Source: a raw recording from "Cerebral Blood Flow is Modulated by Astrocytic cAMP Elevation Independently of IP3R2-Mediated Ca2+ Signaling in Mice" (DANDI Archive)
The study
Astrocytes wrap the brain's blood vessels. The authors ask whether a rise in astrocyte cAMP changes vessel diameter, and whether that needs calcium release through the IP3 receptor type 2. bPAC, a bacterial enzyme that makes cAMP under blue light, was expressed in mouse cortical astrocytes by AAV.

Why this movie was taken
It is one of many recordings of astrocyte cAMP, astrocyte calcium or blood plasma, with controls and other stimuli for comparison; it was not chosen for what it shows. A bPAC mouse (female, 11 weeks, C57BL/6j, awake) has its somatosensory cortex filmed from above with a one-photon macroscope. Astrocytes carry Pink Flamindo, which brightens as cAMP rises; vessels are dark and single cells are not resolved. Left: fluorescence, fixed contrast. Right: smoothed change from the first 18 s (mid-grey none, white brighter, black dimmer; -19.9% to +19.9%). Blue light is on from 18.9 to 19.9 s; the even flash then is light leaking into the camera. The 150 frames, each averaging 4 raw frames (about 0.8 s), cover 0 to 119.2 s, an excerpt of a longer recording. Motion and bleaching are uncorrected; blood volume, movement and bleaching also alter brightness. Scale not recorded.

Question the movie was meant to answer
Does the brightness of the cortex or its vessels change after the blue-light pulse, and if so when, where and in which direction?

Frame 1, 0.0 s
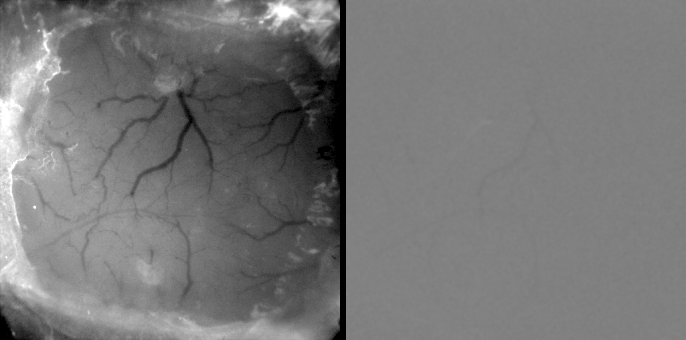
The mouse's somatosensory cortex is at rest before the light pulse, its astrocytes holding a basal cAMP level that sets the Pink Flamindo glow across the tissue. Pial vessels appear as dark branching trees because blood carries no sensor and haemoglobin absorbs light. The thick trunk dividing over the upper cortex is probably a vein, and the thin, paler vessel arching across the lower cortex may be an artery, though shape alone cannot settle this.

In other work, astrocyte endfeet ensheathe parenchymal arterioles and capillaries and can influence the smooth muscle and pericytes that set their diameter. Astrocyte cAMP normally rises when noradrenaline or other ligands activate Gs-coupled receptors; here bPAC will make it directly from ATP, bypassing those receptors. The experiment asks whether that alone changes vessel calibre. Pink Flamindo should brighten if cAMP rises, but dilation would add absorbing blood and darken the signal, so the two could oppose each other.

For now the parenchyma sits almost exactly at its baseline average. Only faint traces follow the central trunk and the arching vessel, slightly darker, and a short line to their upper left, slightly brighter. These probably reflect spontaneous vasomotion or slight brain movement in an awake animal.

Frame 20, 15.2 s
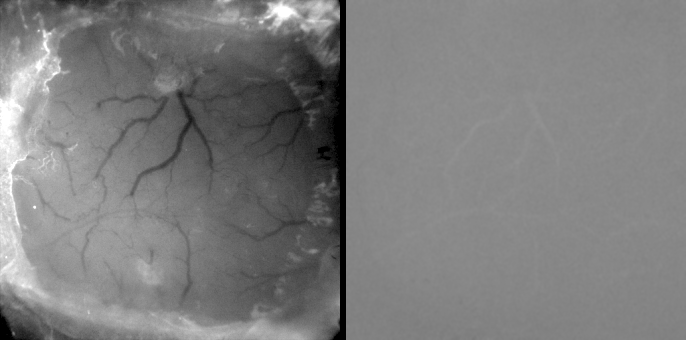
The unstimulated cortex is not perfectly steady. Most of the time the parenchyma stays within about a per cent of its average, but at 6.4 s the whole tissue brightens by roughly 1.5% and is back below average by 8 s. Single vessels flicker too: the central trunk is darker at 0 s, slightly brighter by 2.4–3.2 s and darker again at 8 s. Such reversals fit small vasomotion or brain movement, and do not indicate a sustained change in calibre.

By 15.2 s the tissue has brightened again by 1.3–1.7%, and the vessels, including the central tree and the arching vessel, slightly more. bPAC activation cannot be the cause, because the blue pulse is still almost 4 s away. The arching vessel's dark profile is also paler and about 5% narrower than before, and the cortex shifts very slightly, so a brief constriction and fall in blood volume during a spontaneous arousal or movement is the likeliest reading. A small focus shift could contribute, and a spontaneous astrocyte cAMP rise alone would not readily favour the vessels. Any later response must exceed this recurring fluctuation.

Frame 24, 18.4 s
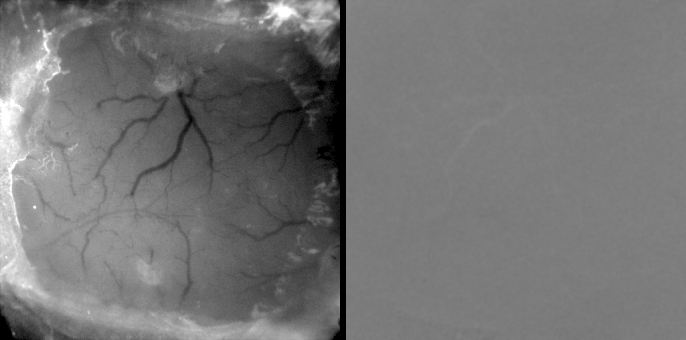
The cortex reverses its spontaneous brightening before bPAC receives any blue light. The parenchyma is still raised at 16.8 s, is near its average by 17.6 s, and sits about half a per cent below it at 18.4 s. The vessels lose most of their extra brightness too, and the arching vessel returns to its resting contrast, although the branch to the left of the central trunk stays faintly brighter than the tissue around it.

At 16.0 and 16.8 s, paired bright and dark streaks appear along the lower edge of the exposed cortex, the mark of tissue shifting sideways, then largely fade. The mouse or its brain therefore probably moved, which strengthens the movement or arousal reading of the earlier rise. The trunk's lower-left branch turns slightly darker than the tissue at 16.8–17.6 s, so blood may be refilling it, but displacement could do the same. In other work, running in awake mice is followed by arterial dilation and more cortical blood (PMC7556878, PMC11931294), which could also explain the slight dimming. The baseline is thus already drifting downwards.

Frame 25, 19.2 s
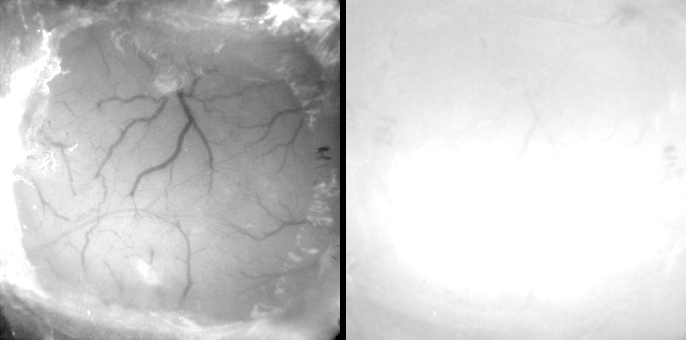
The astrocytes' bPAC is now receiving blue light, so in other work its flavin would be excited and ATP conversion to cAMP would begin within this second. This frame cannot isolate that step, because the jump from about half a per cent below baseline to roughly 16% above it in the upper cortex and 20–24% lower down includes leaked light, and any Pink Flamindo rise is mixed with it.

The central and lower cortex brightens most and the upper cortex less, which suggests that the blue dose may be uneven and bPAC driven hardest there. That is a guess, since the relative change also depends on each region's resting brightness.

The central trunk and its branches gain proportionally less than the tissue beside them, and so does the arching vessel. Haemoglobin absorbs blue light strongly, so this is expected without dilation. Any cAMP or vascular response must be judged once the light is off.

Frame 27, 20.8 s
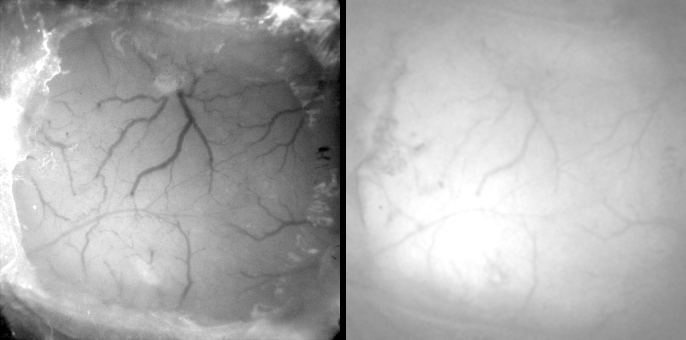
The astrocytes' cAMP is probably already well raised. From 19.2 to 20.8 s the cortex loses only about 4–6%, as the end of leaked light would predict. What remains is larger: about 11% above baseline in the upper cortex, 16% centrally and 19–20% in the patch within the curve of the arching vessel, far beyond the spontaneous fluctuation. In neurons, the cAMP signal made by bPAC peaks within about a second of a flash (PMC8522238), so a rise this early is plausible. The 20.0 s frame may catch the end of the pulse.

Lingering light or photoactivated sensor should explain little of it. In a control mouse from the same study the cortex is back within about 1% of baseline by this time, and in a related mApple-based sensor the photoactivated state halves in under a second (PMC3586699). One control cannot settle it.

The vessels now brighten less than adjacent tissue. The arching vessel's profile is darker and about a tenth wider than before the pulse, whereas the central tree is darker but hardly wider. If the arching vessel is an artery, it has probably begun to dilate.

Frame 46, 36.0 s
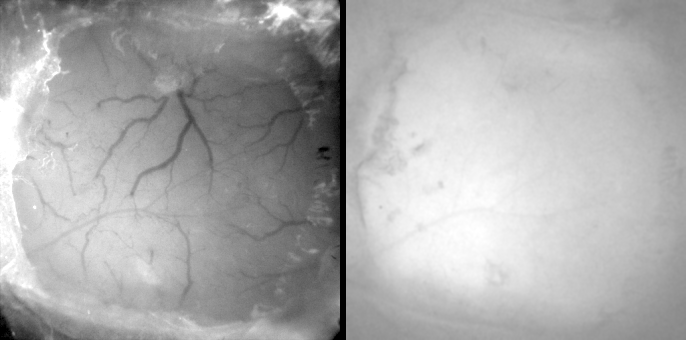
The astrocytes probably hold raised cAMP across much of the cortex. For 15 s the parenchyma stays on a plateau, roughly 10–12% above its pre-pulse level in the upper and right cortex, 15% centrally and 18% at lower left, with no steady climb or fall. Brief peaks at 28.0 and 33.6 s ride on it and reverse within seconds. cAMP production and phosphodiesterase clearance may be nearly balanced, or the sensor may be near its ceiling. A plateau this long far outlasts leaked light.

The vessels diverge. The central tree is darkest at 20.8–21.6 s and loses that contrast by 25.6 s, with a shorter dip at 28.8–29.6 s and only 1–3% extra width. The arching vessel stays relatively dark and its profile is widest at 24–26.4 s, roughly 15–20% above rest, then about 10–15%. Brighter tissue alone would not broaden it, so dilation is likely if it is an artery. In other work blue light alone can dilate arterioles but not veins (PMC5290324), so astrocyte cAMP is not the only candidate.

At 33.6 s the tissue brightens and the arching vessel's contrast nearly vanishes, perhaps from brief narrowing with a slight movement; both have reversed by 36.0 s.

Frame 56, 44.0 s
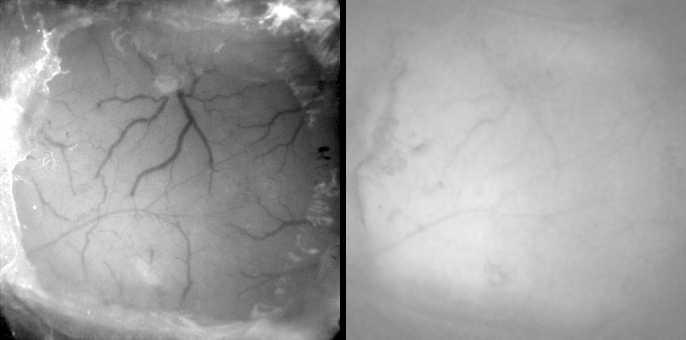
The astrocytes' cAMP readout begins to fall, with quick changes in blood volume riding on it. The central parenchyma is about 12% above baseline at 44.0 s, some 3% below 36.0 s, after dips at 37.6 and 40.0 s that recover by 39.2 and 42.4 s. cAMP is unlikely to swing this fast, and in the same mouse under ketamine-xylazine, after a longer pulse, the decline is smooth, so the dips probably come from the awake animal's circulation or movement.

The vessels respond in sequence. The arching vessel darkens most at 36.8 s, about 2% more than the tissue beside it; the parenchyma and central tree dim most one frame later, at 37.6 s, and the tree's contrast then drops within a second. Blood reaching an artery first, then tissue and veins, would give this order, and a focus shift would not readily do so. It supports calling the arching vessel an artery.

The arching vessel stays darker through 44.0 s, with its thin branches, and remains about 10–15% wider than before the pulse, while the tree is only 1–2% wider. Probable dilation is therefore sustained. Extra blood may mask some cAMP, so the dimming need not all be falling cAMP.

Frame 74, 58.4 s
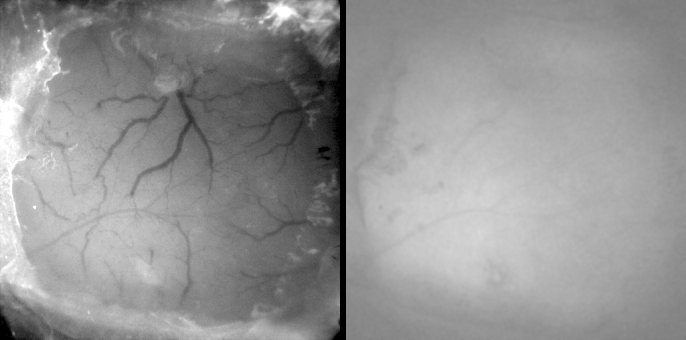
The astrocytes' raised cAMP is probably declining. The parenchyma still sits well above its pre-pulse level, about 9% centrally, but has lost a further 3% since 44.0 s. The loss is not smooth: the tissue holds or brightens slightly to 48.8 s, falls by 51.2–53.6 s, barely changes to 56.0 s, then dims again by 58.4 s. The lower-left cortex remains highest, as it was just after the pulse.

Vessel filling explains this slower dimming poorly. The arching vessel's relative darkness fades at 48.8 s, returns by 51.2 s and is weaker at 58.4 s than at 44.0 s, when its thin branches also stood out; more blood should have deepened that contrast. The vessel nevertheless keeps a profile about a tenth wider than before the pulse, so its probable dilation is shrinking slowly alongside the tissue signal rather than ending.

Phosphodiesterases clearing cAMP after bPAC shuts off would fit the decline. Bleaching is too small to account for much of it: in the control mouse the signal falls only about 1–2% over the whole recording.

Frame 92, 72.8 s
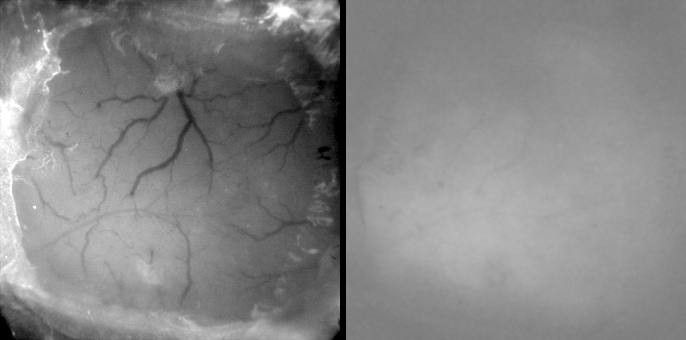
The astrocytes' raised cAMP is probably being cleared further. The parenchyma brightens briefly at 61.6 s, dims by 63.2 s, holds roughly steady to 68.0 s, then dims unevenly. At 72.8 s the lower-left cortex is still about 7% above its pre-pulse average, while much of the upper cortex is only about 2% above it. The brightest region stays the same, as expected if bPAC drive or expression was strongest there. Phosphodiesterase activity would fit this time course, with a small contribution from bleaching.

The vessels keep fluctuating on top of their slower course. The arching vessel is relatively darker at 63.2–68.0 s and loses about half that contrast by 70.4 s, faster than the tissue fades, so lost sensor contrast alone does not explain it. The central tree is slightly brighter at 68.0 s and slightly darker at 72.8 s. Such reversals suggest vasomotion or small movements. Averaged over them, the arching vessel is still somewhat under a tenth wider than before the pulse, whereas the tree has returned to about its resting width.

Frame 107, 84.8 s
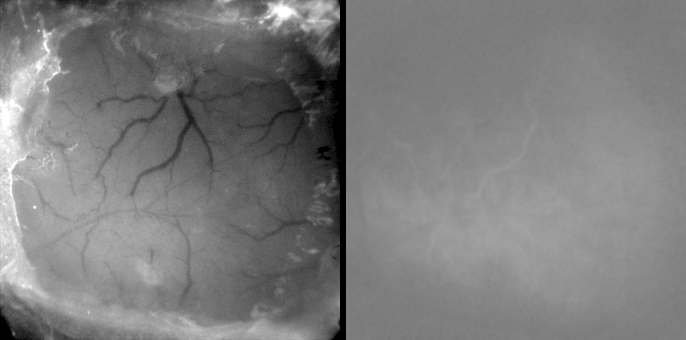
The astrocytes' cAMP signal is probably now close to its resting level in the upper cortex. The parenchyma brightens to 76.0 s, drops sharply by 77.6 s, holds, then dims through 84.8 s, leaving much of the upper cortex within about a per cent of its pre-pulse average. The lower-left, lower-right and right cortex are all about 3% above it, so the lower left no longer leads and the signal there has fallen fastest from its higher start. Phosphodiesterase clearance fits, and bleaching may add slightly.

The arching vessel becomes relatively darker again around 77.6 s as the tissue dims, as modest filling of an artery would predict, and has lost half of that contrast by 84.8 s. Its profile remains about 5% wider than before the pulse, so the probable dilation has nearly, but not wholly, recovered. At 84.8 s the central trunk, its lower-left branch and several smaller vessels turn brighter than adjacent tissue. Venous narrowing could do this, although the parenchyma has not yet brightened with them; a focus shift or better-oxygenated blood are plausible guesses. These vessels show no clear change in width.

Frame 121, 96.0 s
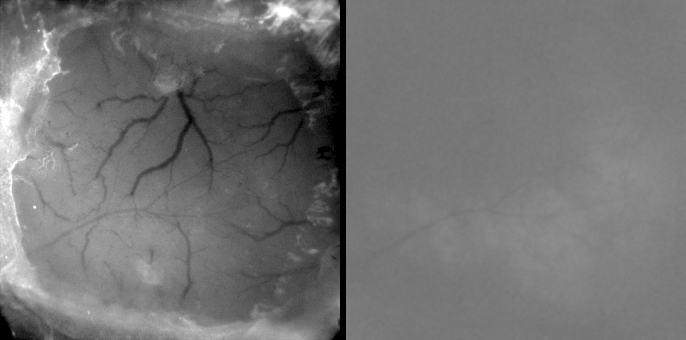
The astrocytes' cAMP signal now looks nearly spent, and spontaneous changes in blood volume probably dominate what remains. By 96.0 s the upper cortex is about a per cent below its pre-pulse average, the lower-left cortex is also at or just below it, and only the lower-right and right cortex stay about 1% above. Bleaching could account for the slight undershoot, so it need not mean cAMP has fallen below rest.

The tissue and central tree brighten together at 85.6–86.4 s, as in the pre-pulse episode; by 88.8 s the tissue has dimmed by several per cent and the tree is darker than its surroundings. This coupling makes brief blood loss and refilling a better explanation for the vessel brightening at 84.8 s than a change in oxygenation alone, although a focus shift could still contribute.

The arching vessel and its branches darken distinctly at 96.0 s as the tissue dims, while the central tree is nearly neutral. Arterial filling ahead of the veins would fit. This is a single-frame change so far, on a vessel whose width has almost returned to rest.

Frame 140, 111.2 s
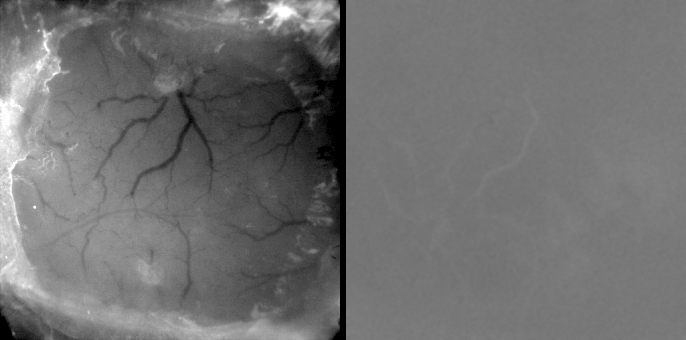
The astrocytes' cAMP signal has probably returned to rest. By 111.2 s the parenchyma is about 1–1.5% below its pre-pulse average, and the right cortex, last to fall, is within half a per cent of it. A control mouse drifts down by a similar amount over the same time, so bleaching explains the undershoot and may hide a small residue of cAMP. The late residue favours the right rather than the lower-left cortex, which suggests that clearance was slower there, and that a strong initial response did not predict a long one.

Blood volume probably drives the early swing. The arching vessel's darkness has gone by 96.8 s, so it was not a lasting dilation; at 98.4 s the central tree is brighter than the tissue, and by 100.8 s the tissue dims by about 2% and the arching vessel is darker again. Averaged over this interval, the arching vessel is within 2–3% of its resting width.

From 102.4 s the trunk's lower-left branch stays slightly brighter than its surroundings, joined variably by smaller vessels to its left, while the arching vessel is nearly neutral. If these are veins, slight narrowing or better-oxygenated blood could explain it, as could a small focus shift.

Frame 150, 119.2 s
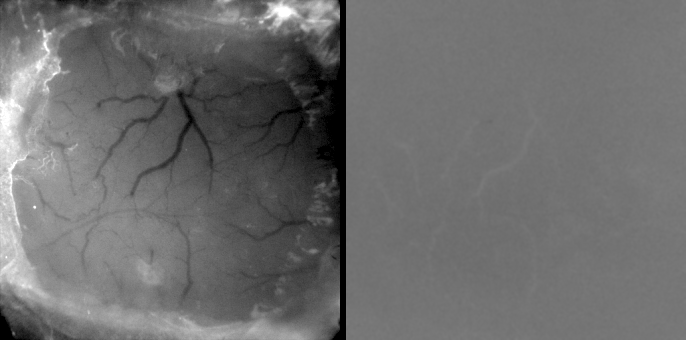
The astrocytes show no renewed cAMP rise. The parenchyma drifts from about 1% to about 2% below its pre-pulse average, and the right cortex now matches the rest. Phosphodiesterase clearance would fit this return to rest, with bleaching giving the undershoot and perhaps hiding a small residue.

The vessels keep fluctuating. The trunk's lower-left branch loses most of its extra brightness by 112.8 s, regains some at 116.0–116.8 s, loses it by 117.6 s and has it again at 119.2 s. The upper-left branch brightens separately at 113.6–116.8 s. By 119.2 s the vessel descending beneath the arch is faintly brighter too; it has followed the central tree more than the arching vessel, so it is probably another vein. Small vasomotion, changing blood oxygenation or focus shifts could each do this.

Overall, the cortex brightened with the pulse, held a plateau and recovered over roughly 70–85 s, as transient astrocyte cAMP would predict. The arching vessel widened by up to about 15–20% and returned to near its resting width over a similar time, while the presumed veins barely changed. Whether cAMP caused that dilation, rather than blue light itself, needs the same arteries filmed without bPAC.

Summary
Blue light should make bPAC convert ATP to cAMP inside astrocytes, bypassing Gs-coupled receptors; phosphodiesterases then clear it. Pink Flamindo reports the balance, while absorbing blood and movement distort the readout.

Before the pulse, the cortex stayed near baseline apart from brief rises of about 1.5% at 6.4 and 15.2 s, probably movement and blood volume. When the light ended, only about 4–6% of the jump was lost. The tissue then held a plateau to about 36 s, roughly 10–12% above baseline in the upper and right cortex and 18% at lower left. It fell gradually, regaining baseline at about 89 s in the upper cortex and 98–103 s elsewhere, and ended about 2% below, as bleaching would predict. Astrocytes therefore probably held raised cAMP for over a minute.

The arching vessel, probably an artery, darkened and widened after the pulse and recovered slowly. The central tree, probably a vein, darkened for a few seconds but hardly widened.

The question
Yes. The cortex brightened across the field with the pulse, most at lower left, and stayed bright until it declined from about 36 s. The frame at 19.2 s mixes leaked light with any response. A control mouse given the same pulse is back within 1% of baseline by 20.8 s, so light leakage and sensor photoactivation explain little of the rise.

The vessels changed too. The arching vessel's dark profile was about 10% wider by 20.8–23 s, 15–20% wider at 24–26 s, 10–15% at 40–48 s, about 5% at 80–96 s and near rest after 98 s. Brighter tissue alone does not broaden it, and a second awake recording of this mouse repeats the widening at about 12%. The presumed veins widened by 1–3%. This is probably arterial dilation. Its cause stays open, because blue light alone can dilate arterioles but not veins (PMC5290324), and no matching artery could be identified in the control mouse.

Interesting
1. The arching vessel changes about one frame (0.8 s) before the tissue, and the central tree follows: it darkens at 36.8 s, they at 37.6 s. Arterial filling passing to capillaries and veins would give this order. Confidence is moderate. Label plasma, film faster and measure both diameters.

2. The arching vessel's probable dilation lasts as long as the cAMP signal. Astrocyte cAMP may sustain it, or a light-triggered relaxation may recover slowly by coincidence. Confidence is moderate in the widening, low in its cause. Give bPAC-free mice the same pulse over a similar artery, and vary the light dose.

3. The upper cortex loses half its signal by about 59 s, the lower and right cortex by about 66–70 s, although upper and right began equally bright. Uneven bleaching is unlikely, since both end at nearly the same level. Phosphodiesterase activity, bPAC lifetime or local light dose may differ. Confidence is high in the pattern, low in its meaning. Map expression and light, and inhibit phosphodiesterases.

